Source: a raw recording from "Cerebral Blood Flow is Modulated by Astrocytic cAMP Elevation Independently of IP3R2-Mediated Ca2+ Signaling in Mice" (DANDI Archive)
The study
The authors ask whether a rise in cAMP in mouse cortical astrocytes, which wrap the brain's blood vessels, changes vessel diameter, and whether this needs calcium release through IP3R2. AAV delivers bPAC, a bacterial enzyme that makes cAMP under blue light, to astrocytes. Controls, IP3R2 knockouts, startle and whisker stimulation serve as comparisons.

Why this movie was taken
It is one of many recordings, not chosen for what it shows. Somatosensory cortex of an 11-week female C57BL/6j bPAC mouse under ketamine-xylazine is seen from above with a one-photon macroscope. Astrocytes carry Pink Flamindo, which brightens as cAMP rises; vessels are dark and single cells are not resolved. Left: fluorescence, fixed contrast, gamma 0.7. Right: smoothed change from the first 18 s (mid-grey none, white brighter, black dimmer; ±21%). Blue light is on from 18.9 to 19.9 s; the even flash then is light leaking into the camera. The excerpt runs 0 to 119.2 s in 150 frames 0.8 s apart, each averaging 4 raw frames. Motion and bleaching are uncorrected; these and blood volume also alter brightness. Scale not recorded; the view may be rotated or mirrored.

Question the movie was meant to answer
Does the astrocyte cAMP signal change with a 1 s blue-light pulse, and if so when, where and for how long?

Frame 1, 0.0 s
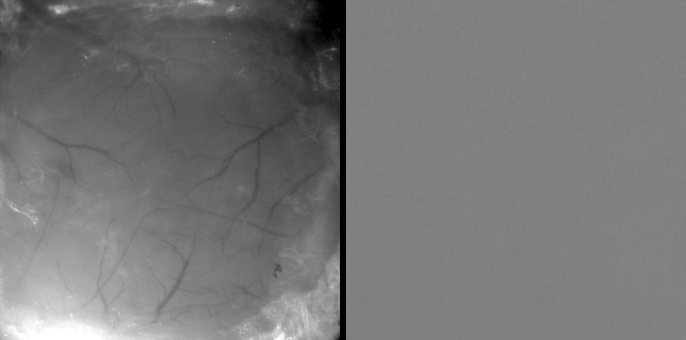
Cortical astrocytes are at rest here, holding a steady baseline of cAMP before any light is given. The change map is almost uniformly mid-grey, including over the central cortex in the close-up, so Pink Flamindo reports no region departing from its early average.

These astrocytes tile the cortex and press their endfeet against its vessels, where they can influence vascular tone. Their cAMP normally reflects a balance between adenylyl cyclases, driven by receptors such as those for noradrenaline, and phosphodiesterases that break it down. Xylazine, an α2 agonist, probably keeps noradrenaline release low under this anaesthesia. The blue pulse will bypass those receptors: bPAC should convert ATP to cAMP directly, and in other work it stays active for some seconds after the light ends. The wider study asks whether such a rise alters vessel diameter and needs IP3R2 calcium release.

Branching surface vessels look dark because haemoglobin absorbs light, and finer branches run between the larger trunks. The sensor signal between them is a blur of many astrocytes. Its unevenness, with bright margins, could reflect expression, illumination or tissue at the window edge, so it cannot be read as a map of cAMP concentration.

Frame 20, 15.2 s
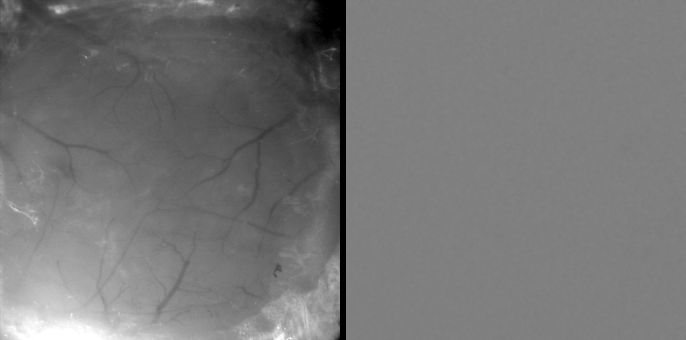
The astrocytes hold their cAMP steady through these 15 s, still before the blue pulse. The Pink Flamindo change map stays mid-grey across the cortex, with no patch, wave or vessel-shaped outline rising above the fine grain. The surface vessels also keep their course and show no obvious change in calibre at this resolution.

That steadiness suggests cAMP production and breakdown are balanced when averaged over many cells, though small or single-cell fluctuations would be lost in the blur. The only trend is a very slight, even dimming of about 0.3% over the interval, which suits bleaching better than a cAMP change. Nothing suggests that the imaging light is progressively activating bPAC: Pink Flamindo is excited by green-yellow light, which bPAC absorbs poorly. A slow cAMP rise offset by bleaching, or a constant dark activity of the enzyme, could still be hidden, because the map shows only change relative to this same period. A much larger later departure would be easier to attribute to the pulse, but over a further 100 s this drift could add up to about 2%.

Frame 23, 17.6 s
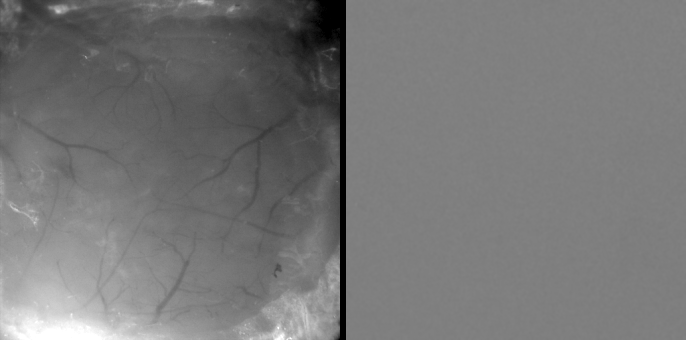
The astrocytes are still at their resting cAMP level about a second before the blue pulse. Pink Flamindo brightness stays at its early average across the cortex, with no change beyond the faint grain that varies from frame to frame, and the surface vessels keep the same visible outlines. The tissue therefore shows no spontaneous cAMP surge, and no obvious shift in blood volume, that is already under way and could be mistaken for the start of a response to light.

This last stretch also belongs to the averaging period, which makes it a reference for what follows and not an independent test of stability.

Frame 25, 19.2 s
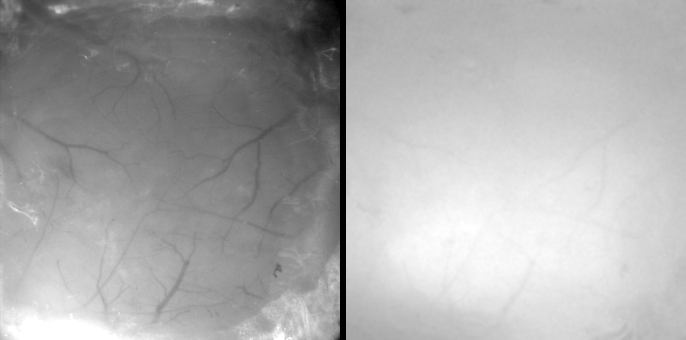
The astrocytes are now under the blue pulse, so bPAC is probably being switched on and starting to convert ATP to cAMP, but this frame mixes that with blue light leaking into the camera. The cortex is at baseline at 17.6 s. The frame at 18.4 s is evenly brighter by less than 1%, even at the dark margins, because the pulse begins within its averaging window. The map then jumps to about 17% above baseline in the central cortex and 8 to 10% at the margins by 19.2 s.

A control mouse shows an equally abrupt jump during its pulse, so the jump alone proves nothing about cAMP. Speed does not exclude cAMP either: in neurons, bPAC-driven currents peak about 1.2 s after light onset (PMC8522238). Judging from the leak in a longer-pulse recording of the same mouse, roughly half of the central brightening here could be the sensor, if the blue power was the same.

The brightening is strongest over the central and lower cortex, which may reflect the blue beam's profile, early cAMP, or both. Larger vessels appear as faint darker lines, probably because haemoglobin absorbs blue light strongly and vessels carry no sensor. That needs no change in diameter, and the vessels show no obvious calibre change. Only a signal that outlasts the pulse could report cAMP.

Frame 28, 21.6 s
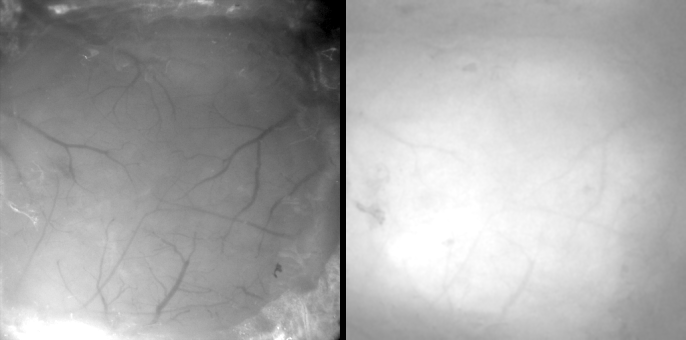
The cortical astrocytes now appear to hold raised cAMP: Pink Flamindo stays bright across the cortex after the blue light ends, and brightens slightly further from 20.0 to 21.6 s. Toward the window margins, brightness falls sharply by 20.0 s as the leaked light disappears, leaving a broad response of about 18 to 20% in the central and lower cortex. It does not spread as a wave, which fits bPAC being switched on in many cells at once and, probably, still making cAMP faster than phosphodiesterases remove it. The upper cortex gains most in these seconds, from about 11 to 13%, while the lower cortex barely changes, perhaps because cAMP or the sensor is already near a ceiling where the light was strongest.

Blue light can also brighten mApple-based sensors directly. In a control mouse given a longer, 3 s pulse, however, the afterglow is only 1 to 3% in the first frame after the light and gone within about 3 s. In cultured cells, blue light alone likewise changed Pink Flamindo little (PMC5544736). Direct brightening can therefore explain little of this persisting signal, although sensor expression in the control is not known to match.

Vessels appear as darker lines, probably because they contain no sensor, and show no clear calibre change.

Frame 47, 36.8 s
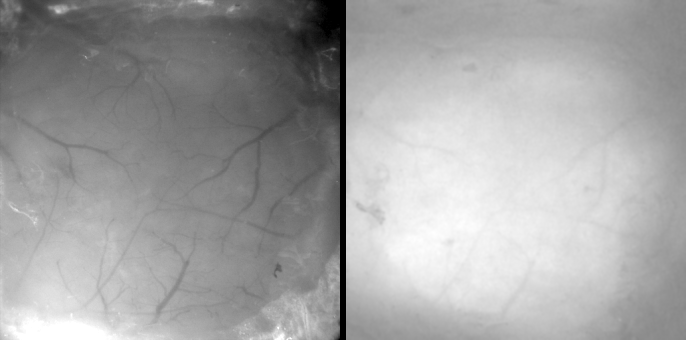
The astrocytes still appear to hold cAMP well above rest 17 s after the light ended, but the response has passed its peak and is beginning to subside. Pink Flamindo peaks near 24 s, stays on a plateau until about 28 s, then dims slowly and broadly, keeping more than 90% of its peak in most of the cortex at 36.8 s. The upper cortex loses about as much as the brighter lower cortex, and so slightly more of its own response. Saturation of the display touches only a few per cent of the map, so this flat top belongs to the tissue or the sensor.

Such a plateau suggests that Pink Flamindo is near its ceiling, or that remaining bPAC activity balances breakdown. bPAC relaxes in the dark over roughly 10 to 20 s in other work, so phosphodiesterases probably now begin to outpace synthesis. Photoswitching of the sensor is unlikely to last this long: in a control mouse it faded within about 3 s even after a longer pulse. Bleaching alone fits poorly, given the nearly flat baseline, but greater blood volume could contribute by absorbing more light. Vessel outlines strengthen and fade slightly in the map, yet no calibre change is clear, so any vascular effect is unresolved.

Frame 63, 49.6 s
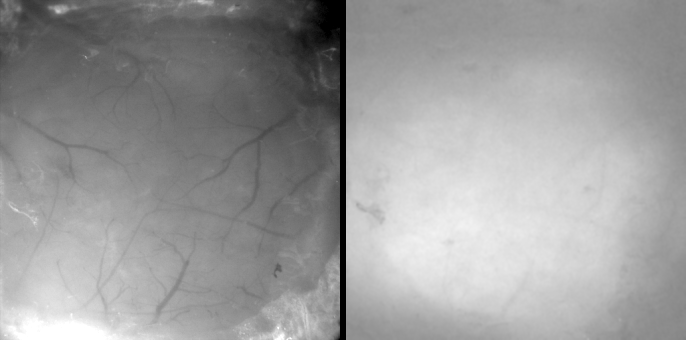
The astrocytes are now clearing cAMP faster than they make it, yet they remain well above rest 30 s after the light ended. Pink Flamindo dims across the whole cortex from 36.8 to 49.6 s, faster than before, with no second rise. Recovery is uneven: the upper cortex is down to about 70% of its peak while the lower cortex keeps nearly 90%. The weakly responding flank also keeps nearly 90%, so the regions nearing rest first are not simply those that responded least. Local differences in how much cAMP was made, or in how fast it is cleared, probably matter. By now bPAC is probably mostly inactive, leaving phosphodiesterases to set much of the decline, though slow sensor kinetics could also shape it.

The vessel outlines in the map fade somewhat more than the surrounding signal. Lack of sensor alone would predict roughly proportional fading, so it may not be the whole explanation: a transient rise in blood volume or calibre could be easing, but slow drift could contribute and no diameter change is resolved directly.

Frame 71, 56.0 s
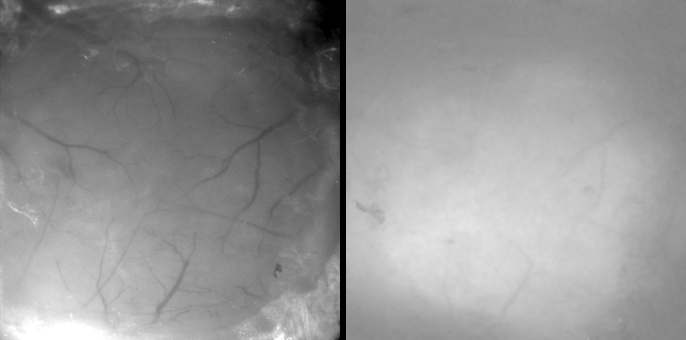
The astrocytes keep clearing cAMP, but 36 s after the light ended they are still well above rest over most of the cortex. Pink Flamindo dims smoothly from 49.6 to 56.0 s, with no second rise, and the fall is now among the quickest parts of the recovery in the upper cortex. That region has lost about half of its response, and only its uppermost margin is close to baseline, while the lower cortex and one flank keep about three quarters of theirs. The raised area therefore shrinks from the upper cortex downward. Because the flank responded weakly yet recovers late, this is not one shared decay in which weak regions simply finish first. Local light dose, expression or clearance could set the order, with no need for cAMP to move between cells.

With bPAC probably mostly relaxed, such a long response suggests that phosphodiesterases are clearing a large load that held the sensor near its ceiling, or that the sensor releases cAMP slowly. Bleaching may add a little to the dimming.

Two larger vessels stand out again slightly as darker lines in the map by 56.0 s. A steady easing of blood volume would not predict this, so small movements or vascular fluctuations may explain the varying outlines, and the vessels show no clear calibre change.

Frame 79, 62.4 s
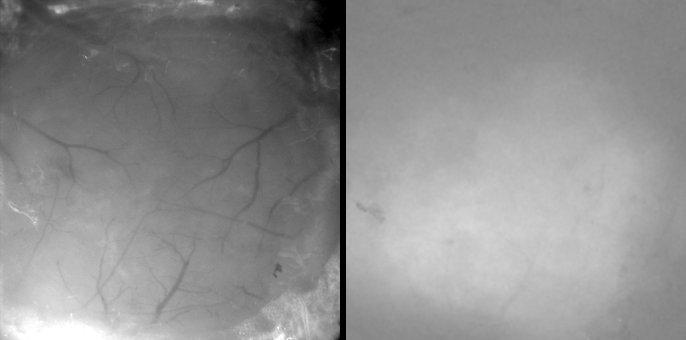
The astrocytes are now lowering their cAMP at close to the fastest rate of the recovery, but 42 s after the light ended they have not returned to rest. From 56.0 to 62.4 s Pink Flamindo falls from about 12 to 10% above baseline in the central cortex and from about 14 to 12% in the lower cortex. A fall that gathers speed after a plateau fits a sensor coming off its ceiling as phosphodiesterases reduce a large cAMP load.

The upper cortex dims too, from about 6 to 4%, and is still above its early average. Because it had less left, it has lost more of its response than the lower cortex or the late flank, which keep about two thirds of theirs. The raised area goes on receding from the upper cortex toward these slower regions, and no region rebrightens.

The larger vessels' outlines in the map strengthen and fade slightly between neighbouring moments, and are faint again at 62.4 s. This supports small movements or brief vascular fluctuations over a steady diameter trend, and the vessels show no clear calibre change.

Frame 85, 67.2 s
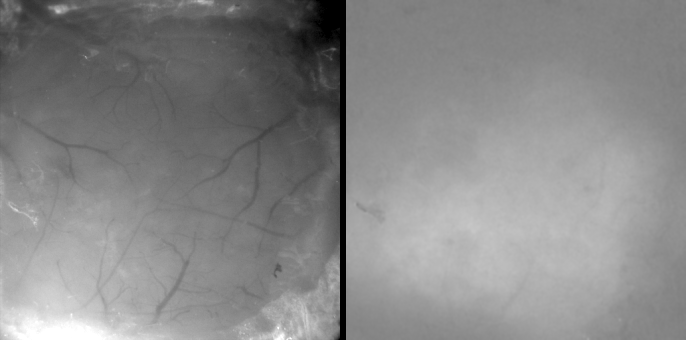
The astrocytes are still bringing cAMP down quickly, and 47 s after the light ended they remain clearly above rest through the central and lower cortex. Pink Flamindo falls there by a further 2% or so from 62.4 to 67.2 s, without rebrightening, so the central cortex is now at about half of its peak response. This fits phosphodiesterases removing what remains in many astrocytes in parallel, with little new synthesis, although slow unbinding of cAMP from the sensor could look similar.

The upper cortex dims in the same seconds from about 4 to below 3%, keeping roughly a quarter of its response, while the lower cortex and one flank keep more than half. Residual cAMP is therefore still clearing in the upper cortex. Bleaching or a small rise in blood volume could add to the dimming, but the slight drift before the pulse was far slower than this fall.

The vessels show no clear calibre change; their faint outlines in the map still come and go.

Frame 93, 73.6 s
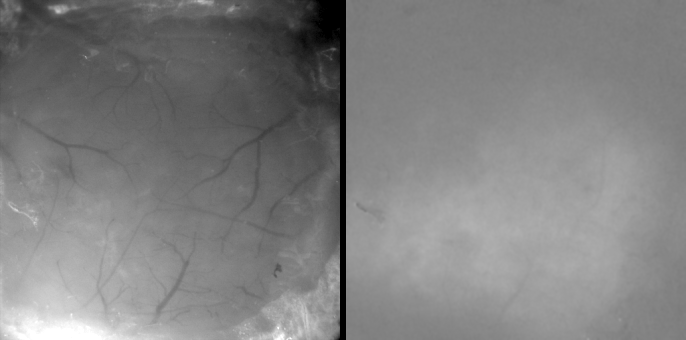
The astrocytes are still working through the cAMP made after the pulse, and 54 s after the light ended much of the central and lower cortex remains modestly above rest. Pink Flamindo dims smoothly from 67.2 to 73.6 s without a second rise, and the upper cortex is now almost at its early average. The remaining signal lies mainly in a broad lower area and along one flank, which keep about 40% of their peak response. That flank responded only moderately, whereas the opposite part of the central cortex responded more strongly and is already below a fifth of its peak. Regional recovery time therefore does not follow response size, and probably reflects local light dose, expression or clearance.

The central and lower cortex loses more signal than the nearly recovered upper cortex. A uniform fractional loss from bleaching would not by itself produce that difference, so local cAMP clearance by phosphodiesterases probably dominates. Sensor unbinding or regionally varying blood volume could still contribute.

Faint vessel outlines fade and return within these seconds while the vessels show no clear calibre change, so they do not reveal a sustained vascular response.

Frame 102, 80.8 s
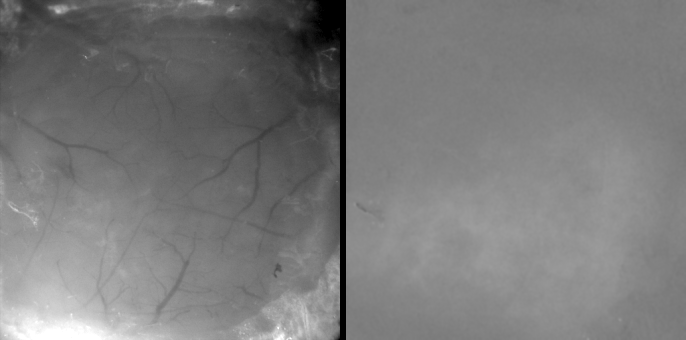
The astrocytes have now cleared most of the cAMP signal, but 61 s after the light ended the lower cortex and one flank still sit above rest. Pink Flamindo dims smoothly from 73.6 to 80.8 s without rebrightening. The lower cortex and the flank keep about a quarter of their peak response, while the upper cortex and the opposite central cortex keep only about a tenth, although that central part had responded more strongly than the flank. That fits phosphodiesterases emptying many astrocytes in parallel, with little synthesis left to oppose them, but from different starting loads or at different local rates.

The upper cortex has reached about its early average and may be dipping just below it. If that dip persists, bleaching or added blood volume probably contributes, and the remaining cAMP elsewhere would be slightly underestimated.

A small, blurred patch within the lower cortex is weaker than its neighbours and keeps its place. Its fixed position suggests local differences in expression, light dose or blood absorption, not a new cAMP event. The vessels show no clear calibre change.

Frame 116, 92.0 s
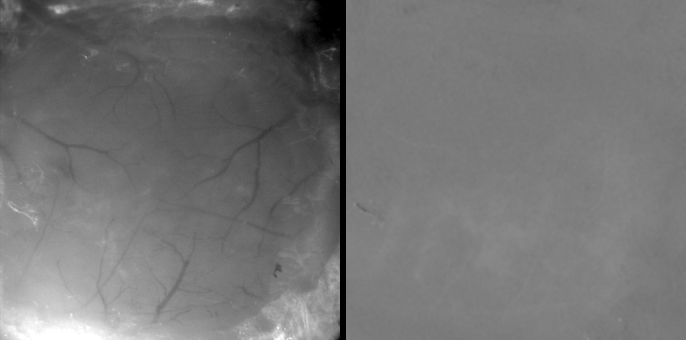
The astrocytes have cleared nearly all of the measured response, and 72 s after the light ended only a faint, patchy excess remains in the lower and central cortex. From 80.8 to 92.0 s Pink Flamindo dims slowly there and fades in place, with no rebound or moving front, so phosphodiesterases are probably finishing the job as cAMP approaches rest.

The upper cortex now sits slightly below its early average, so the dip suspected at 80.8 s has persisted. Bleaching or added blood volume probably contributes, although cAMP falling below its starting level cannot be excluded. The early average is therefore no longer a secure zero: cAMP in the lower cortex could still be somewhat raised even where the map looks neutral, making the end of the response hard to date.

A thin vessel in the upper cortex appears faintly brighter than its surroundings in the map. Slight movement or narrowing could cause this, but no calibre change is clear.

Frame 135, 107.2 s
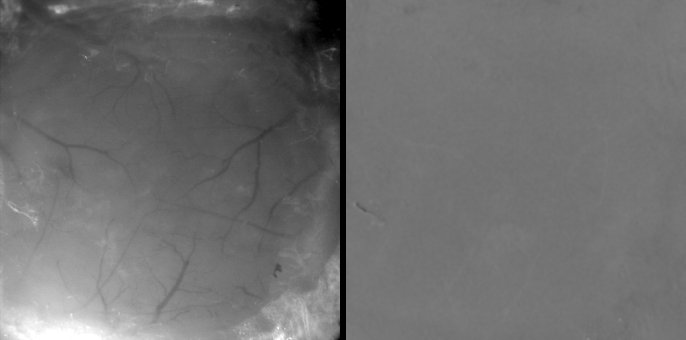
The astrocytes have probably finished clearing most of the cAMP made after the pulse: 87 s after the light ended, the lower cortex barely differs from its surroundings. From 92.0 to 107.2 s its patchy Pink Flamindo excess dims in place, leaving one faint island in the lower central cortex that shrinks without spreading or rebrightening. That island may be the last slightly raised cAMP where the response was strong.

The upper cortex dims too, and most of the map now sits just below its early average. This shared loss suits bleaching, added blood volume or cAMP slipping below its starting level, so it no longer tracks phosphodiesterase activity alone. The regional contrast is the safer guide, and it is nearly gone.

Several thin vessels now come and go as faintly brighter lines. Sensor-poor vessels could simply dim less than the tissue around them, so my mention of narrowing needs no calibre change, and none is clear.

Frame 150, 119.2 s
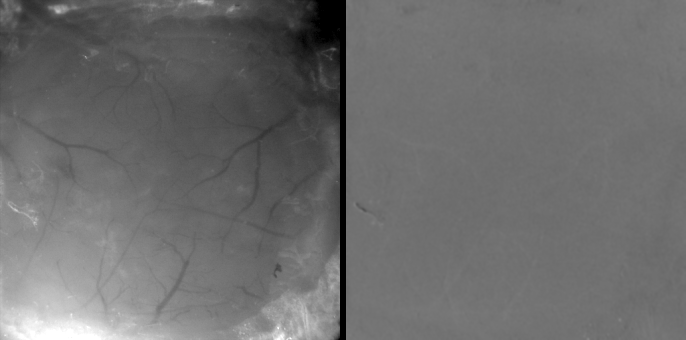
The astrocytes have probably come back close to resting cAMP, about 99 s after the light ended. The last faint island of Pink Flamindo signal in the lower central cortex fades in place from 107.2 s and is barely separable from its surroundings by about 115 s, with no rebound before the excerpt ends. Most of the cortex dims slightly further, ending about 2.4% below its early average. The faint dimming before the pulse would by itself predict roughly 2%, and a control mouse ends about 1.5% low, so bleaching probably explains most of the loss; blood volume or a slight cAMP undershoot could add to it.

I called regional contrast the safer guide, but its loss shows only that regions have evened out; a small, uniform excess of cAMP could still be hidden.

Overall, the response was broad, began with or just after the pulse, held a plateau to about 28 s, fell fastest around 60 s and took over a minute to fade, earlier in the upper cortex than in the lower cortex and along one flank. That fits bPAC synthesis followed by phosphodiesterase clearance. The brief afterglow of the control mouse makes a direct effect of light on the sensor a poor explanation for it. Vessels remain as faint bright lines in the map, without clear calibre change.

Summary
Astrocytes set cAMP by balancing cyclase synthesis against phosphodiesterase breakdown; here bPAC adds a light-driven source and Pink Flamindo reports the net level across many unresolved cells. The signal stayed at baseline until 17.6 s; the very slight, even rise at 18.4 s is the first of the leaked light. Leak and sensor were mixed at 19.2 s, but the cortex remained bright after the light ended, peaked near 24 s (about 12% over the whole map, up to about 20% in the lower cortex) and held a plateau to about 28 s. The signal then fell without a second rise, fastest around 60 s, reaching half of its peak at about 61 s averaged over the field. It was weak at 80.8 s and barely separable by about 115 s. Recovery was ordered: the upper cortex reached half first, near 55 s, and the lower cortex and one flank last, near 67 to 70 s. This fits synthesis in many astrocytes at once, followed by bPAC relaxation and phosphodiesterase clearance, with the sensor probably near its ceiling at first. By 119.2 s the cortex sat about 2.4% below its early average, mostly what the slow drift before the pulse predicts, so probably bleaching. The two best-defined surface vessels showed no widening as large as about 5%; smaller changes, and smaller vessels, are not resolved.

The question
Yes, the signal changes, and the change is most likely cAMP. Pink Flamindo is flat from 0.0 to 17.6 s and raised after the light ends, clearly at 21.6 s. Leakage hides the exact onset, around 19 to 20 s. The response covers most of the cortex, is strongest in the lower and central part, and is weaker toward the upper cortex and margins. It is at about half at 61 s, slight at 80.8 s and nearly gone by 107 to 119.2 s, so it lasts roughly 60 to 90 s; baseline drift prevents an exact end. In a control mouse given a longer, 3 s pulse, the direct effect of light on the sensor was 1 to 3% just after the light and gone within about 3 s; its sensor expression is not known to match.

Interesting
1. The response outlasts bPAC's expected activity: in neurons, bPAC-driven currents halve in about 10 s (PMC8522238). A 3 s pulse in the same mouse gave no larger plateau but a longer one, reaching half about 15 s later on average. That suggests a sensor near its ceiling while a large cAMP load is cleared; slow sensor unbinding alone would not depend on dose, although saturated phosphodiesterases would also fit. Confidence is moderate. Test graded weaker pulses, a lower-affinity sensor and phosphodiesterase inhibitors.

2. Recovery differs between regions by up to about 20 s, and not by response size: one flank responded weakly yet recovered late, while the opposite central cortex responded strongly and recovered early. The same order recurs in two other recordings of this mouse, so it is a property of the preparation. Recovery time follows the local strength of leaked blue light closely, so light dose is the likeliest cause; bPAC expression, clearance rate and tissue optics remain possible. Rotating the beam, or mapping bPAC expression, would tell them apart.

3. By 119.2 s thin vessels look faintly brighter than the tissue in the map. Sensor-free vessels should bleach less than sensor-filled tissue, which would suffice; slight narrowing or slow drift is possible. Confidence in the cause is low. Compare no-pulse recordings, a cAMP-insensitive sensor and simultaneous haemoglobin imaging.

